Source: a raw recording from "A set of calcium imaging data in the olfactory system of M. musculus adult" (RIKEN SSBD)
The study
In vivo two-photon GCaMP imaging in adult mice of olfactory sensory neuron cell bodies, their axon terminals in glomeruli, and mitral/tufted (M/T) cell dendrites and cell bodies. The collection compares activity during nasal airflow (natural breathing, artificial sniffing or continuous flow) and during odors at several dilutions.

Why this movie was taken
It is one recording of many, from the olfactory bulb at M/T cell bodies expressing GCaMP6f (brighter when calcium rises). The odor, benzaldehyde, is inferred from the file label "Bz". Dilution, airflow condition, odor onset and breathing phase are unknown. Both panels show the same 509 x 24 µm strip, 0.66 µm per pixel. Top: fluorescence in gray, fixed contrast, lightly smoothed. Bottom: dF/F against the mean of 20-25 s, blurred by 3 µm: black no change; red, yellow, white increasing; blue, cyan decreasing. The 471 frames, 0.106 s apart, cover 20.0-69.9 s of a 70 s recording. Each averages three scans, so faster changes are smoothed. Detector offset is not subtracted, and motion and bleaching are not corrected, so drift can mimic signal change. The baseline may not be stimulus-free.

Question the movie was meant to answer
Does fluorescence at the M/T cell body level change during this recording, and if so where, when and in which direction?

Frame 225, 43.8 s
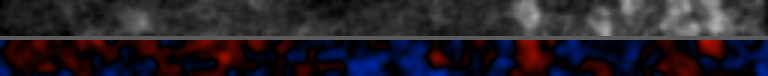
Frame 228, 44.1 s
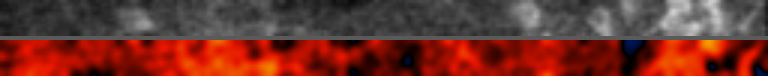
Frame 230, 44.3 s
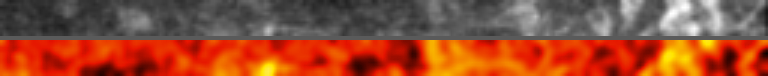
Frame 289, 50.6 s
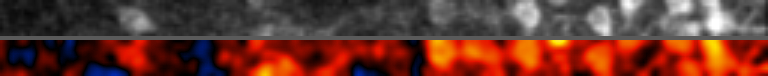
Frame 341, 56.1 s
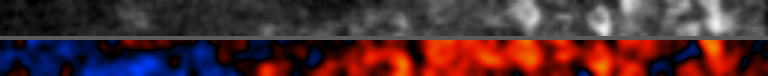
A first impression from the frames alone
M/T somata spread out in phase while their mean calcium is raised. In the notes' measurements, somata peaked within about 70 ms of one another before 44 s. During the elevation the isolated soma and early cluster somata peaked about 70-150 ms before the strip mean, the dim-nucleus pair about 130 ms after it, and the edge-cut soma later still. The 0.6 s period was kept. Global light changes, blood flow or rigid movement would not readily give each soma its own phase. Inhalation-locked M/T firing is known to differ in latency between cells. The inference is that the stimulus reorganised a common beat into a cell-specific sequence, possibly through different glomeruli or different mitral and tufted timing. Calcium kinetics and three-scan averaging limit confidence.

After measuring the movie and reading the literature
Neurons beating together shift apart during likely odor
Output neurons of a mouse's smell center pulse almost together, about 1.7 times a second (probably the sniff rhythm), and during a 12-second rise in activity, probably the odor, eight of ten measured cell spots kept that rhythm but changed when they peaked, four earlier and four later.

What could not be tested comes first: there is one trial, no replicate movie, no airflow or odor trace, no unaveraged scans and no cell typing. Odor, airflow and mechanism are therefore inferred.

Mitral and tufted cells, the output neurons of the olfactory bulb, are paced by air moving through the nose. Here somata and neuropil share a 0.6 s calcium rhythm, and most structures brighten from about 44 to 56 s, most simply read as the odor period.

The first reader's observation holds in narrower form. Eight of ten somatic regions changed peak time by more than 50 ms at every level of neuropil subtraction, with 99% intervals excluding zero. Four peaked earlier: the isolated soma by 126 ms and three neighbouring cluster regions by 51-117 ms. Four peaked later: the dim-nucleus pair by about 90 ms, another edge soma by 77 ms and a bright soma by 155 ms. The three cluster regions touch, so the number of cells may be smaller. Raw spread rose from 25 to 142 ms. Pre-stimulus windows of equal length never exceeded 30.5 ms, and noise around a common phase never exceeded 16 ms.

Processing does not readily produce this. Motion correction leaves the lags alone, never-clipped pixels give the same shifts, and averaging three scans keeps 95% of the rhythm and treats both periods alike. Smoothing would pull neighbours together. Slow indicator kinetics would not advance some cells while delaying others. Aliasing of a faster rhythm is not formally excluded.

Several measurements go against the full reading. The edge soma near the pair, the latest in the original finding, and the dim soma at x432 lose their shifts when neuropil is removed. Baseline synchrony is partly shared neuropil: after subtraction the pair is already 90 ms or more late. The order during the elevation then correlates with the earlier order (rank 0.67, p=0.03; 0.55, p=0.12 without the edge soma), so I withdraw my suggestion that the order is new. Only five of the eight shifts reverse by at least half afterwards. Neuropil phases also diverge, and relative beat amplitude falls.

Cell-specific phase shifting by odor remains the best explanation, at about 80%. Glomerular origin, mitral versus tufted identity and inhibition are untested. The nearest opened paper, PMC6597857, shows cell-specific inhalation-linked timing during odor; relative to it, only the before-to-during comparison in this strip is left. The likely source, Iwata and colleagues 2017, names phase coding of odor identity in its title but could not be opened. The effect is real in this recording and, in kind, already known.

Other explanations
1. Neuropil mixing hides phase differences that already exist. For: at 0.7 pre spread rises, the pair is already late, x560 and x432 lose their shifts, and pre order then correlates with elevation order (rank 0.67, p=0.03, n=10; 0.55, p=0.12 without x560). Against: 8 of 10 still shift by 73-153 ms. About 15% as main cause; a definite contributor.
2. Calcium kinetics or indicator saturation. For: relative beat amplitude falls. Against: four regions move earlier and four later, and the three cluster regions gain absolute amplitude. About 3-5%.
3. Phasic suppression on a raised level rather than late excitation: not separable here; a possible mechanism for the delayed four.
4. Motion, focus, blood flow or lamp: in-plane correction changes lags by at most 2 ms; focus change was not measured, but opposite stable lags argue against it. Under 2%.
5. Scan delay: under 36 ms within a scan (about 28 Hz) and identical before and during. Excluded as a cause of change.
6. Three-scan averaging: a symmetric average keeps 95% of a 1.67 Hz signal (calculated) with the same time offset throughout, so it cannot make the change. A 7.8 or 11.1 Hz rhythm could alias to 1.67 Hz in principle; unaveraged scans would exclude it. Display smoothing blurs neighbours together and would reduce differences.

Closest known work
Nearest paper opened: PMC6597857 (passages). Same: GCaMP6f, artificial inhalation, cell-specific inhalation-linked timing of M/T cells during odor, including sister tufted cells. Differs: the passages describe responses triggered by single inhalations (0.25 Hz in the figure read) and no before-versus-during phase comparison at sniff rate.
Left as new relative to that paper: only the measured before-to-during shift in 8 of 10 regions of one strip.
Iwata et al. 2017 (no PMC id found, not opened) probably already covers it; unverified.
PMC7378796 (passages opened): sniff-locked single-cell GCaMP6f, calcium 75-100 ms behind spikes; compares anesthetized with awake, not odor.
PMC8059884 (passages opened): glomerulus- and odor-specific input latency.
PMC10957668, PMC7485133 (passages opened): mitral and tufted firing at different respiratory phases, citing Fukunaga 2012 and Igarashi 2012.
PMC3610170 (passages opened): inhalation-locked M/T responses.

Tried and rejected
Rejected as causes: in-plane motion, scan delay, three-scan averaging, clipping, noise around one phase, moving reference, kinetics alone. Rejected as examples: edge soma x560 and soma x432, whose shifts do not survive subtraction consistently. Withdrawn: the claim that the elevation order is unrelated to the baseline order, which holds only for raw lags. Narrowed: recovery, from general to 5 of 8 at coefficient 0.7.

